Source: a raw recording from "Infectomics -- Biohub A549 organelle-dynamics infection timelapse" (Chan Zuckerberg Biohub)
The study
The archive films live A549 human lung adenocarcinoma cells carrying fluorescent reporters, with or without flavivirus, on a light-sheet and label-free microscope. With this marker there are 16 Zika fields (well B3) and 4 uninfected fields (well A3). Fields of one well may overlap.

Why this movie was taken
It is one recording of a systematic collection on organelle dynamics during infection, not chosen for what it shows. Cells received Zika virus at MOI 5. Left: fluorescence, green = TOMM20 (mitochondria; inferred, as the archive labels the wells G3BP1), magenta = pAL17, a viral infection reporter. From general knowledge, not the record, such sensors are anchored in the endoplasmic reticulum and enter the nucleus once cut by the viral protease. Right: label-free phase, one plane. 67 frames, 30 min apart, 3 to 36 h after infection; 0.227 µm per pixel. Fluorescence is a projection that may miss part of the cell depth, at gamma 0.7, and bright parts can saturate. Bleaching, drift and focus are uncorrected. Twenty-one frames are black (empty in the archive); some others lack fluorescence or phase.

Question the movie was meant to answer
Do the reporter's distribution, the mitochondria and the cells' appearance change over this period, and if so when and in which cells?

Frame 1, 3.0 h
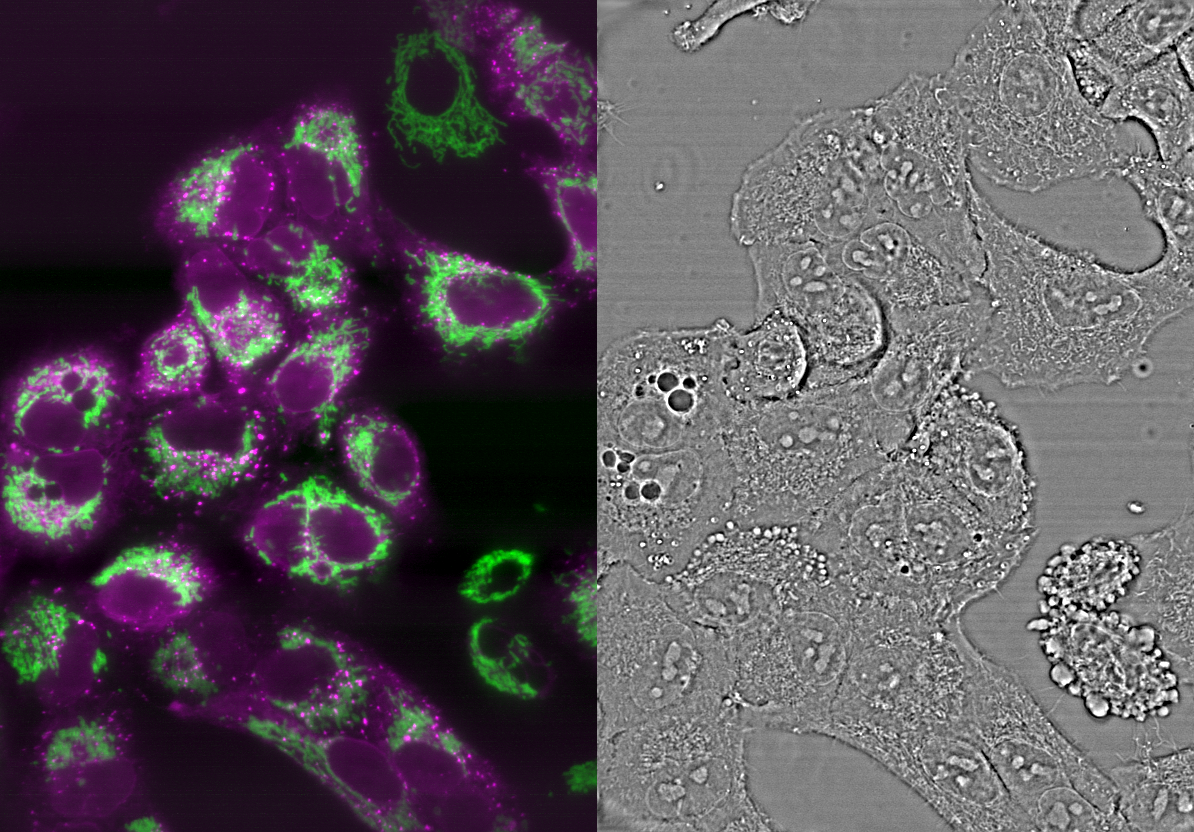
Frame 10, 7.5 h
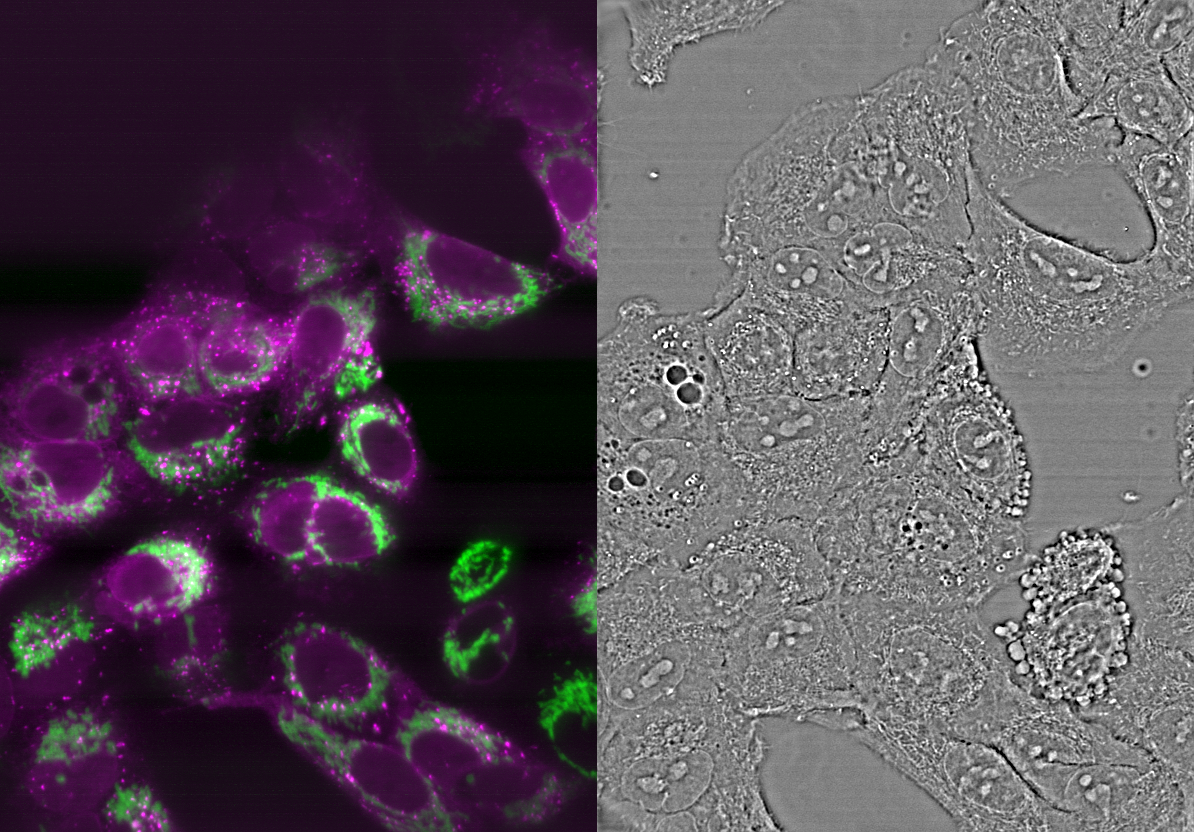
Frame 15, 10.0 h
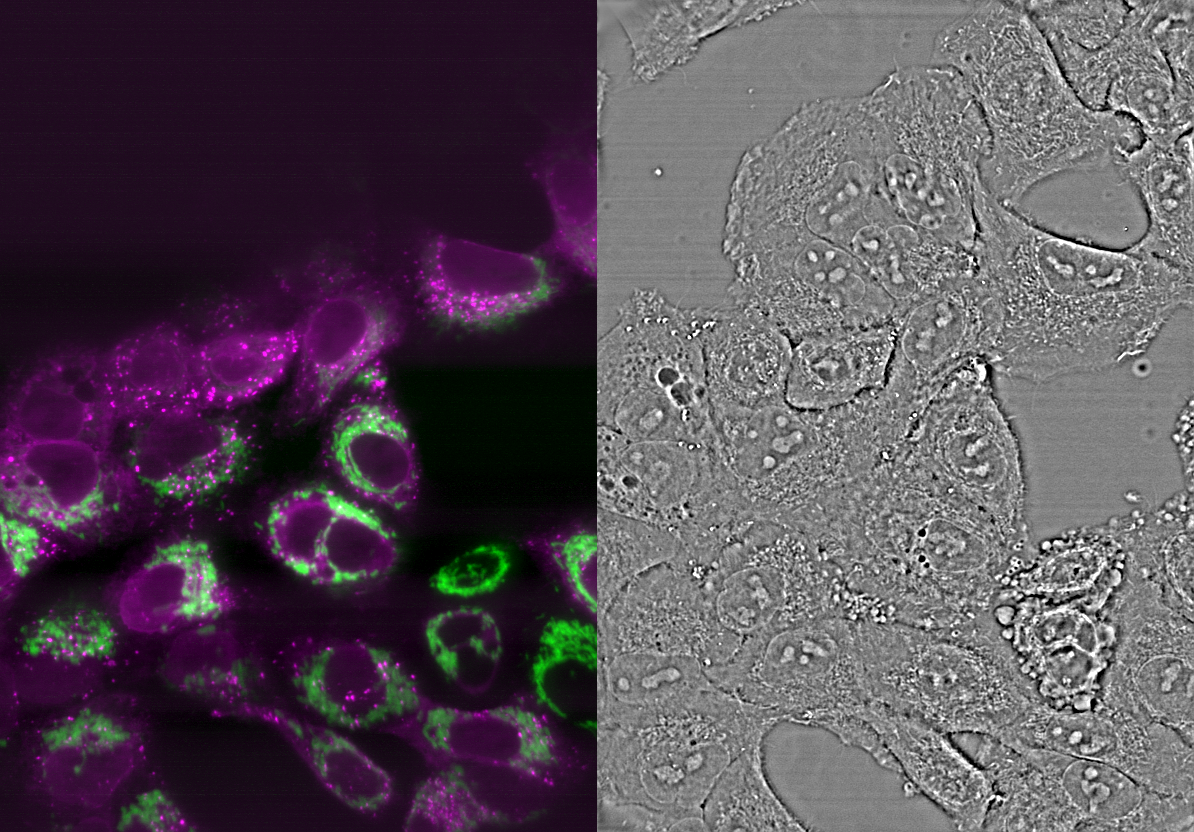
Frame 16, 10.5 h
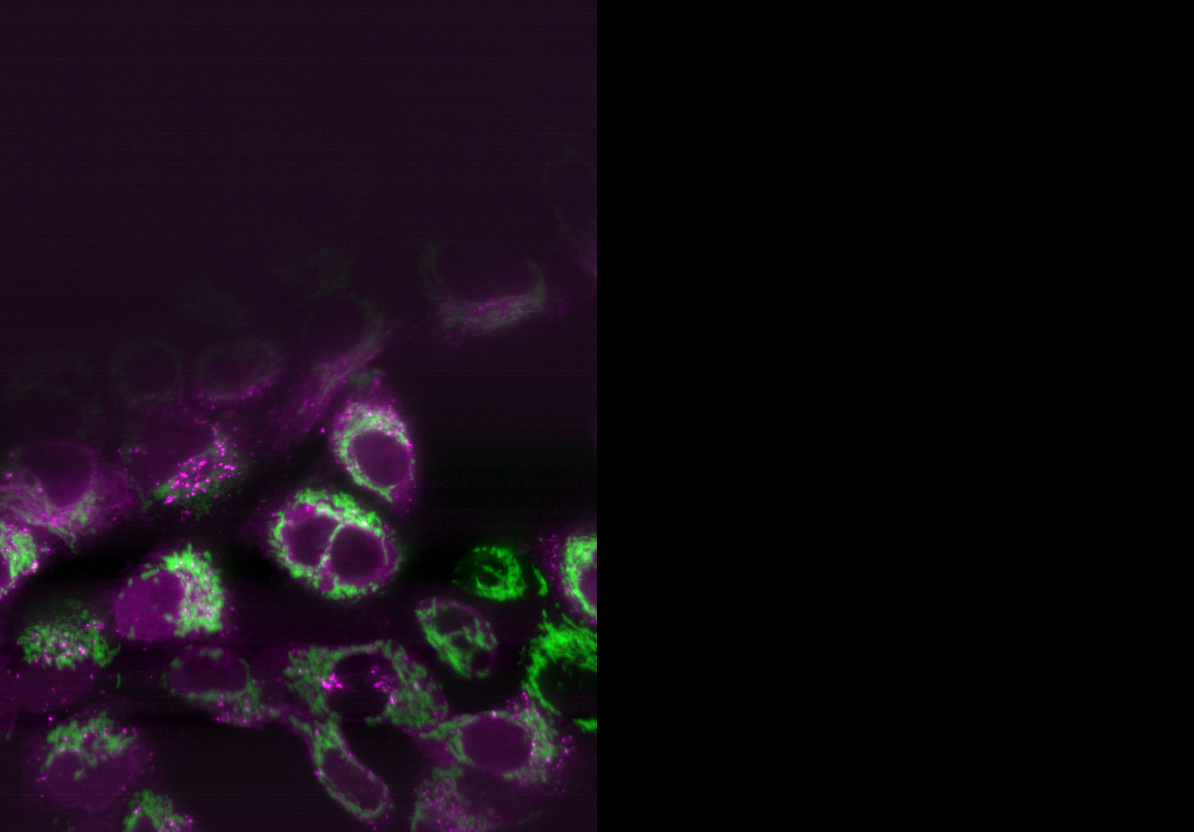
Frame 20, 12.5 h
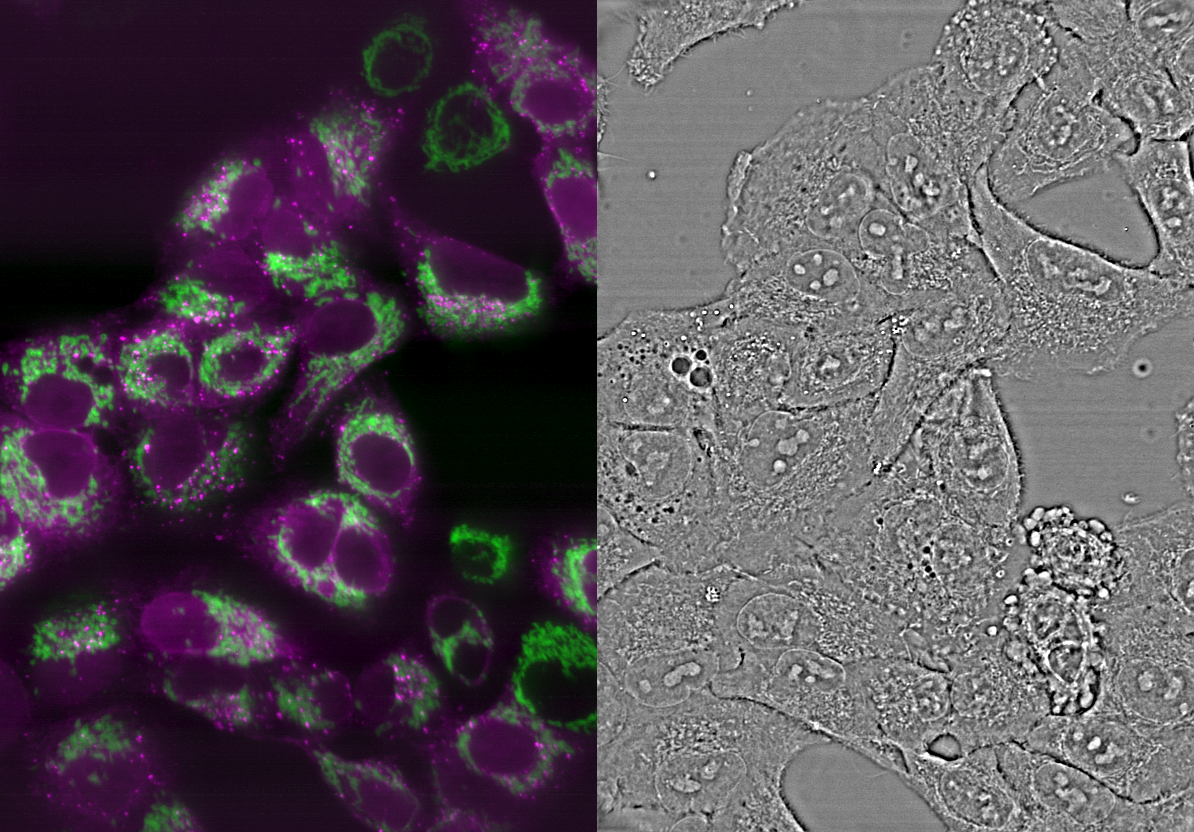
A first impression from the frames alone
Mitochondria sit to one side in several filled cells and ring the nucleus in dark ones, and some of this asymmetry exists before filling. Seen: from 24.5 to 36 h several filled nuclei have TOMM20 massed on one flank, whereas central dark nuclei are mostly encircled. The two upper cells and the bright cell, among the first to fill, already had one-sided mitochondria at 3 to 13.5 h. Inference: mitochondrial placement may separate the two states where fragment length did not. Because it came first in these cells, it may mark a polarised or permissive cell state and not a viral effect. Exceptions exist: two filled daughters above the close pair keep rings, and the vacuolated edge cell was not clearly one-sided.

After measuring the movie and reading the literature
Lopsided mitochondria do not mark Zika-filled cells
A few cells in this Zika movie had mitochondria on one side of the nucleus before their infection reporter filled it, but in four infected fields this lopsidedness was as common in unfilled cells (16 of 40) as in filled ones (27 of 63), it also occurred without virus (14 of 57), and it did not predict which of 56 cells filled.

The test that decides this finding came out against it: one-sided mitochondria neither separate filled from dark cells nor predict filling across the four infected fields measured. Outlines and fates were not blind, and all infected fields share one well.

The named cells are described correctly. At 3 h the two upper cells and the bright cell of the main movie have mitochondria on one flank (R 0.74, 0.69, 0.69; synthetic half ring 0.64, ring 0.00). The reader's exceptions also hold. The 13.5 h view of the upper cells is unreliable, because their green signal is largely lost in that frame.

The contrast does not hold. At 35 h, R exceeds 0.5 in 7 of 19 filled and 4 of 9 dark nuclei in the main movie, and in 27 of 63 filled and 16 of 40 dark nuclei over four fields (medians 0.45 and 0.46, p = 0.85). Rim width and jittered outlines do not change this. Uninfected fields show it too: 14 of 33 nuclei at 3 h and 14 of 57 at 35 h. Filled cells do exceed late uninfected cells slightly (p = 0.047, uncorrected), but dark cells in the infected well have the same median, so a well difference may explain it.

Prediction fails as well. Of 56 cells followed from 3 h, those that filled, or whose daughters did, had median R 0.54 (n=32) and those that stayed dark 0.61 (n=24; p = 0.38). Within fields, the filled cell was the more one-sided in 57 of 126 pairs. The main movie alone leans the reader's way (32 of 44 pairs, with only four dark cells), and its four earliest fillers are more one-sided (p = 0.018), but they are the cells that suggested the idea. The other three fields give 18 of 39, 3 of 13 and 4 of 30. A shift below about 0.1 in R could have been missed, and projection of the cell depth could blur one. Reporter level at 3 h was higher in cells later filled (p = 0.044), an untested confound.

By eye, selected late filled cells have mitochondria wrapped round a mitochondria-poor zone that presses into the nucleus (9 hand-picked nuclei). That it is a replication compartment is inferred; no viral stain exists and an automatic shape measure showed no trend. It resembles published one-sided Zika and West Nile replication vesicles in A549 cells, with mitochondria gathering there in West Nile infection by 30 h.

Conclusion: a true description of a few cells, a common arrangement in these fields with or without virus, and no demonstrated marker of infection. Why mitochondria sit to one side was not tested.

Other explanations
(1) Late viral effect: mitochondria drawn to one-sided replication vesicles. For: printed for WNV in A549 by 30 hpi, with ZIKV vesicles also one-sided (PMC13288479); in 9 hand-picked filled nuclei mitochondria wrap a mitochondria-poor zone indenting the nucleus, unlike 3 hand-picked uninfected cells. Against: asymmetry is no higher in filled than dark cells and falls, not rises, from 3 h (0.53 to 0.45, p = 0.06; empty arc p = 0.015). As cause of the sidedness, about 10%. That the form of the mass changes is separate, about 60%, unmeasured; the one automatic shape measure, solidity, showed no trend.
(2) Pre-existing permissive state: about 8%; supported only in the main field.
(3) Reporter level: nuclear magenta at 3 h is higher in cells later filled (0.17 v 0.12, p = 0.044), so who looks filled may partly reflect expression; reporter-negative cells cannot be scored. About 40% as a contributor.
(4) Imaging: dim tops explain the 13.5 h upper-cell view, not 3 h. A projection that misses depth can make a ring look one-sided or hide mitochondria over the nucleus; it acts on all groups and could blur a small real difference.

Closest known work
PMC13288479 (passages read) is nearest: WNV and ZIKV replication vesicles cluster on one side of the nucleus in A549; mitochondria are broadly distributed in mock cells and at 16 hpi WNV and condense onto the one-sided vesicles by 30 hpi. Same cell line and similar late arrangement; differs in fixed cells and in showing mitochondria for WNV. What is left here is a negative: one-sidedness is also common without virus and at 3 h, and did not predict filling. PMC10754076 (passages read): live ZIKV ER compartments converging by the nucleus; no mitochondrial placement in the passages read. PMC9640912 (passages read): protease-cut ER reporter entering the nucleus from about 8 h with DENV. PMC7381349 (passages read): ZIKV fragments mitochondria. PMC10374626 (passages read): cell-state features predict HSV-1 infection. PMC7785723, PMC10766649, PMC5915449: abstracts only.

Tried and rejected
Empty-arc width, 12 and 40 px rims, and jittered outlines: same null. Automatic patch tracking drifted at divisions and edges; unclear cells were left out and fates read by eye from strips, with a parent scored by its daughters. Automatic solidity of filled nuclei: low at all times, masks merged or ragged, no trend; not evidence for indentation. One ellipse under-describes dented nuclei, and abutting nuclei inflate R. My first submission listed main cell 3 and 000003 cell 10 as counterexamples; both were withdrawn as unclear.

